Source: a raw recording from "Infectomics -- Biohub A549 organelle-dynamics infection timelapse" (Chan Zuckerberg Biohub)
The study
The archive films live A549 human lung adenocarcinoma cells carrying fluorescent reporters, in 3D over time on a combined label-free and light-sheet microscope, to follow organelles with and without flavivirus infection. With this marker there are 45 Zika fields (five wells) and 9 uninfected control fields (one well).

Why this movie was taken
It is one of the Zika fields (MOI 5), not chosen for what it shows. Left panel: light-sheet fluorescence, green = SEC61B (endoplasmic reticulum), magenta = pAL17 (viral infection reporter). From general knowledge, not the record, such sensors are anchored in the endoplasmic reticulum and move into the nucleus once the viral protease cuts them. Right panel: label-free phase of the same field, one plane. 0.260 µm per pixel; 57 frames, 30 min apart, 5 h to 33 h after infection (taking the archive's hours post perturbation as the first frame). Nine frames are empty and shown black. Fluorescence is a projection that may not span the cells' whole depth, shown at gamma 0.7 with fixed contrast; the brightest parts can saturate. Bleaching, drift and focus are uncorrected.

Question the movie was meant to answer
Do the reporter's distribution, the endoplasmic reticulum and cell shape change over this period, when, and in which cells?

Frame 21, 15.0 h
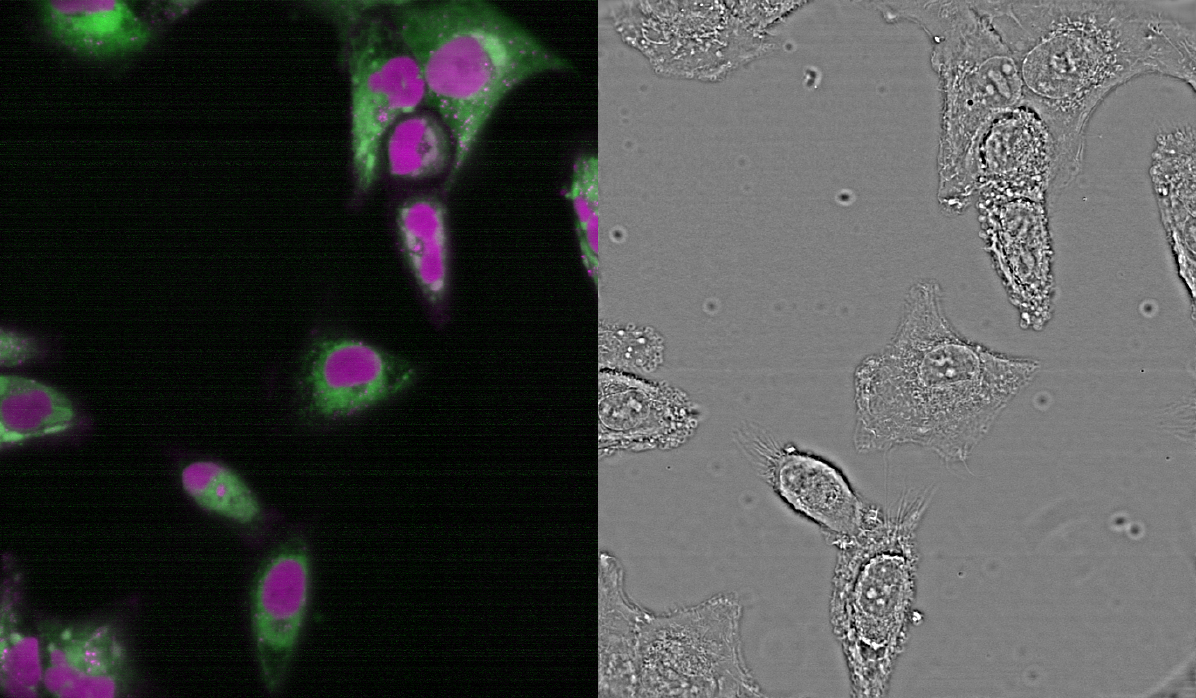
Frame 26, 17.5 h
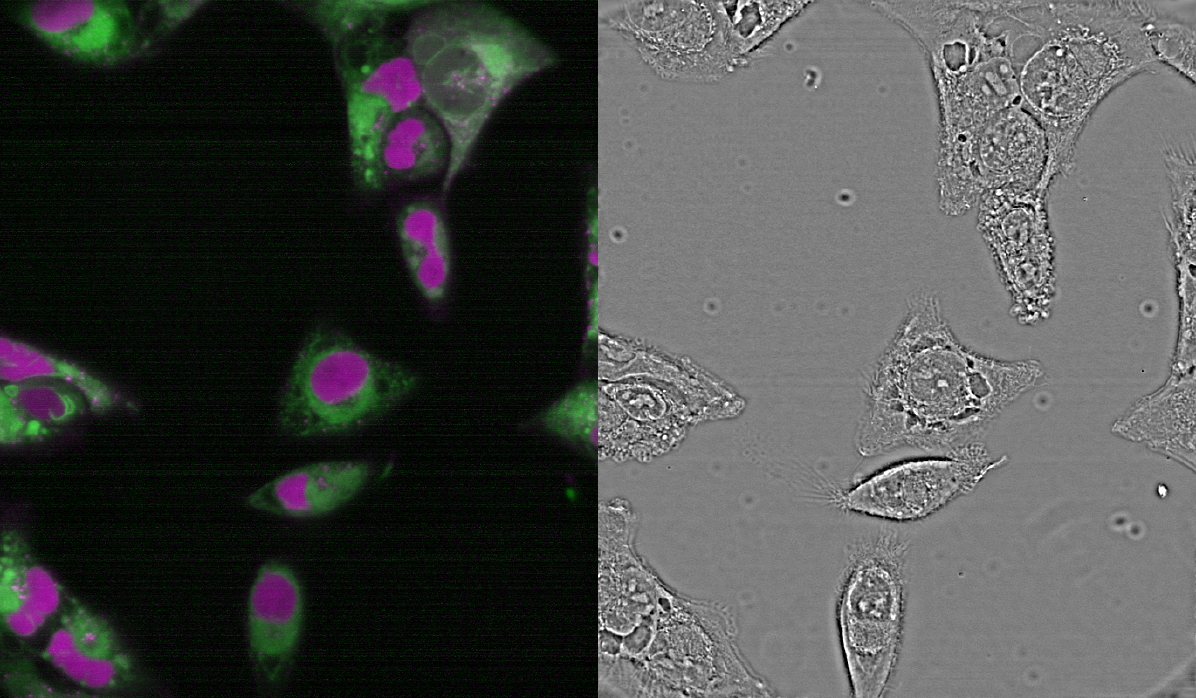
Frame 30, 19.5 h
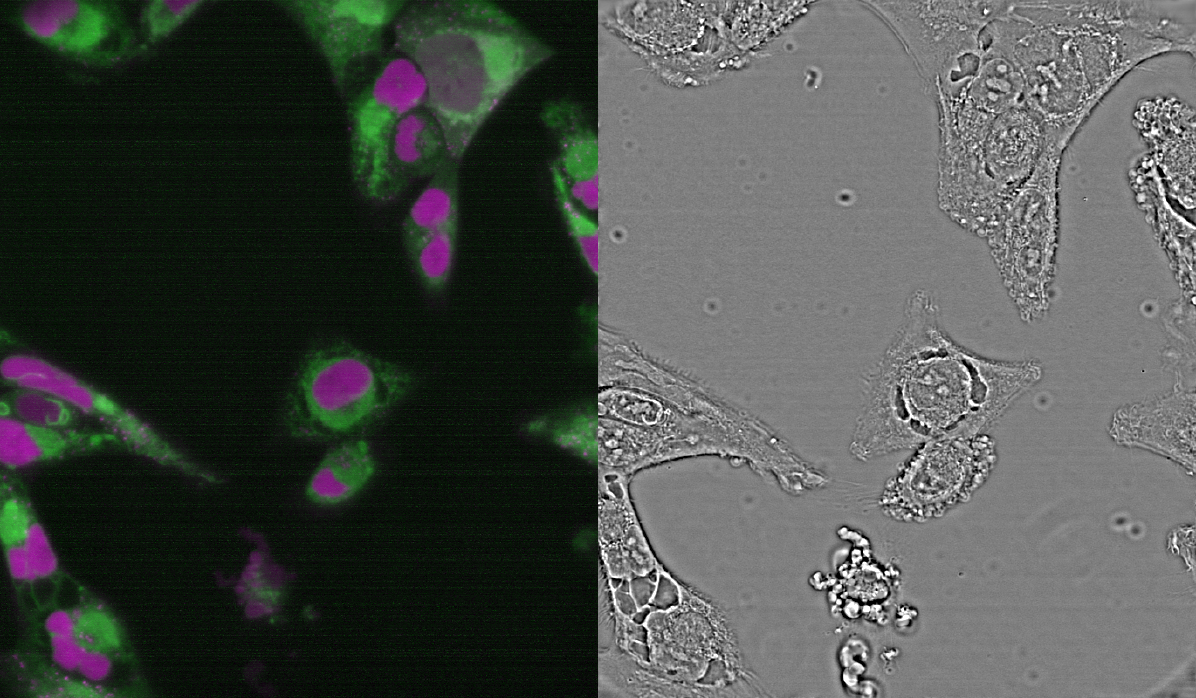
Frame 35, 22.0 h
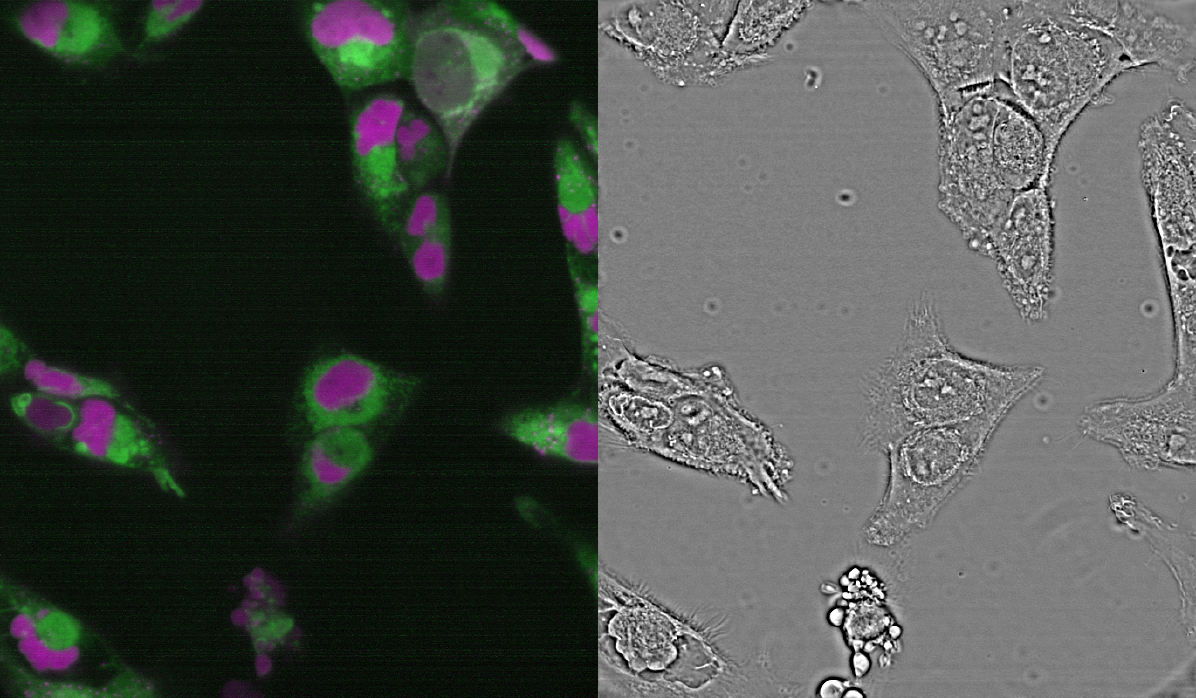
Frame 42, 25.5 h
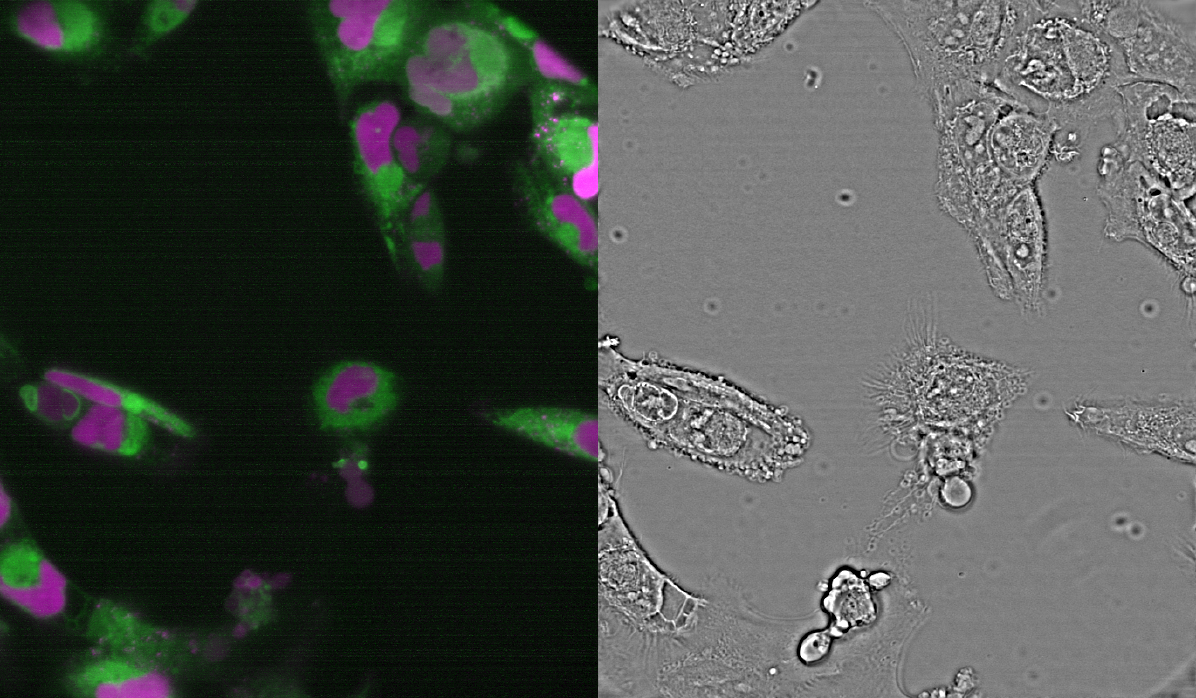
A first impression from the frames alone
One nucleus abruptly loses about half its pAL17, stays dim for hours, partly refills, grows a smooth reporter-filled lobe, then dims again before the cell is lost. Frames: nuclear pAL17 falls between 15 and 16 h while the cytoplasm gains reporter and the nuclear outline persists. It rises again from about 23 h as the nucleus becomes lobed around an ER mass. A smooth, sharply bounded lobe is clear at 26.5-29 h, then fades, and the cell is gone by 30 h. Neighbouring nuclei stay bright during the first loss, so bleaching is a poor explanation. Established: Zika protease can cut nucleoporins (PMC7354628), and ruptured nuclei can reseal. Inference: this is a survivable rupture or import failure, with partial repair and then herniation. A two-step loss with recovery between is not expected from a one-way cleavage sensor.

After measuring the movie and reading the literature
An infected cell's nucleus leaks, refills, then balloons
In one measured cell in a Zika-infected culture, the nucleus lost over half of a fluorescent reporter within an hour while part of the cytoplasm gained some, stayed dim for about six hours, refilled to over half its earlier level, and then pushed out a large membrane-bounded bulge before the cell disappeared.

What is missing comes first. No hole, DNA, lamin or pore marker was imaged, the files hold a projection and not the 3D stack, and the two control movies have little nuclear reporter to lose. Cause and mechanism are therefore untested. The full sequence is measured in one cell.

The sensor is presumed to be tethered to the endoplasmic reticulum and, once cut by viral protease, to enter the nucleus. In the large cell at the top of the field it does so until 15 h. Then linearised nuclear signal drops from 500 to 190 in one hour and to 138 by 17.5 h. The touching nucleus does not change (399 to 398), so bleaching or lamp faults do not explain it. The nuclear outline and nucleoli persist in phase, which argues against mitosis.

Where the reporter goes is only partly shown. The reporter/ER ratio doubles in two of three cytoplasm boxes, but in one mostly because the ER signal falls, and the third does not change. Integrated nuclear signal falls 45% and the cell polygon 15%, so about a third of the loss is recovered there. Projection could produce part of this, if the nucleus swelled or shifted in depth; it would not by itself make red nearly double in the right box with ER constant.

At 17-17.5 h a round SEC61B-rimmed bleb sits on the nucleus and is gone an hour later. The nucleus stays low until 22 h and refills to 294 by 24 h, about 59% of its earlier level. From 25 h it pushes out a smooth, reporter-filled lobe rimmed by SEC61B. The nuclear body dims again from 25.5 to 29 h, without consistent cytoplasmic gain, and by 30.5 h only a fragment of the cell is left.

I favour temporary rupture with slow, partial recovery, then herniation, at about even odds. Pore or import failure is the serious rival: Zika infection reduces nucleoporins (PMC7354628) and the six-hour low state is far longer than the ten-minute repair quoted in uninfected cells (PMC13761373).

A second cell, in one of three other Zika movies (A4), appears by eye to lose and refill its nucleus. None was seen in the other two or in two controls, a weak negative. Dependence on Zika is not shown.

Rupture, repair and blebbing are well known, best matched by PMC13761373. What is left as new is a live record of hours-long loss and recovery in an infected culture; I found none in print in these searches. Practically, the nuclear signal of such a sensor can fall in a cell that lives on for hours.

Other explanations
1. Import or pore failure without a hole (about 33%). For: Zika lowers nucleoporins TPR, Nup153, Nup98 (PMC7354628); a small cleaved reporter (size not stated for pAL17; GFP-NLS in FlavER) could leave through pores; the long low state fits. Against: speed, a single cell, bleb at 17-17.5 h, recovery. Not separable here.
2. Depth, swelling or thickness change (about 8%). For: the projection may not span the cell; nuclear area rises about 18%; the polygon sum falls 15%; ER signal falls in the upper box. Against: integrated nuclear signal still falls 45%, red nearly doubles in the right box with ER constant, phase nucleus stays sharp.
3. Abortive mitosis (about 5%). For: mitosis disperses the reporter (daughters at 9.5 h). Against: cell stays spread; envelope and nucleoli persist.
4. Bleaching, degradation or gain change (about 2%). Degradation could add to the unrecovered signal; the constant neighbour excludes gain and general bleaching.
For the lobe, a plain vacuole is unlikely: it is filled with reporter and appears continuous with the nucleus at 25-27.5 h.

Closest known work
Nearest opened: PMC13761373 (passages): NLS-GFP time-lapse of blebs and repeated ruptures in MEF and HT1080. Same: NLS-reporter rupture read-out and blebs lasting hours. Differs: no infection, repair about 10 min, blebs mostly first.
PMC7354628 (passages opened): DENV/ZIKV infection distends the envelope in EM and reduces nucleoporins through the viral protease. Same: envelope damage in infected cells. Differs: no live leakage or recovery in the passages read.
PMC9640912 (passages opened): ER-anchored NLS reporter cut by flavivirus protease, time-lapse in DENV; passages read describe only rising nuclear signal.
PMC11329780 (abstract only): polyglutamine aggregates cause blebs and often incompletely repaired ruptures.
PMC4962089 (abstract only): repetitive ruptures in lamin A/C-deficient cells.
PMC8310216 (abstract only): picornaviruses perturb transport through nucleoporins.
Left as new: one live sequence, in an infected culture, of hours-long loss, partial refill and a very large SEC61B-bounded lobe. The phenomenon class is known.

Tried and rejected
Automatic nuclear-drop detectors: neither flagged the known event, probably because a bright nucleus touches it (inference), and most reviewed flags were moving, border or dying cells; counts discarded. A slowly dimming two-lobed nucleus in A4 fov7 shows no visible cytoplasmic gain and was not counted. Contours after about 19.5 h spilled over the neighbour and are not used. Some hand-placed lobe and cytoplasm disks missed their target (lobe disks at 17.5 and 25 h, cytoplasm disks at 23-24 h; the 12.5 h and 27.5 h cytoplasm disks probably hit ER) and are not used. The A4 repeat was not measured: the call budget was spent.

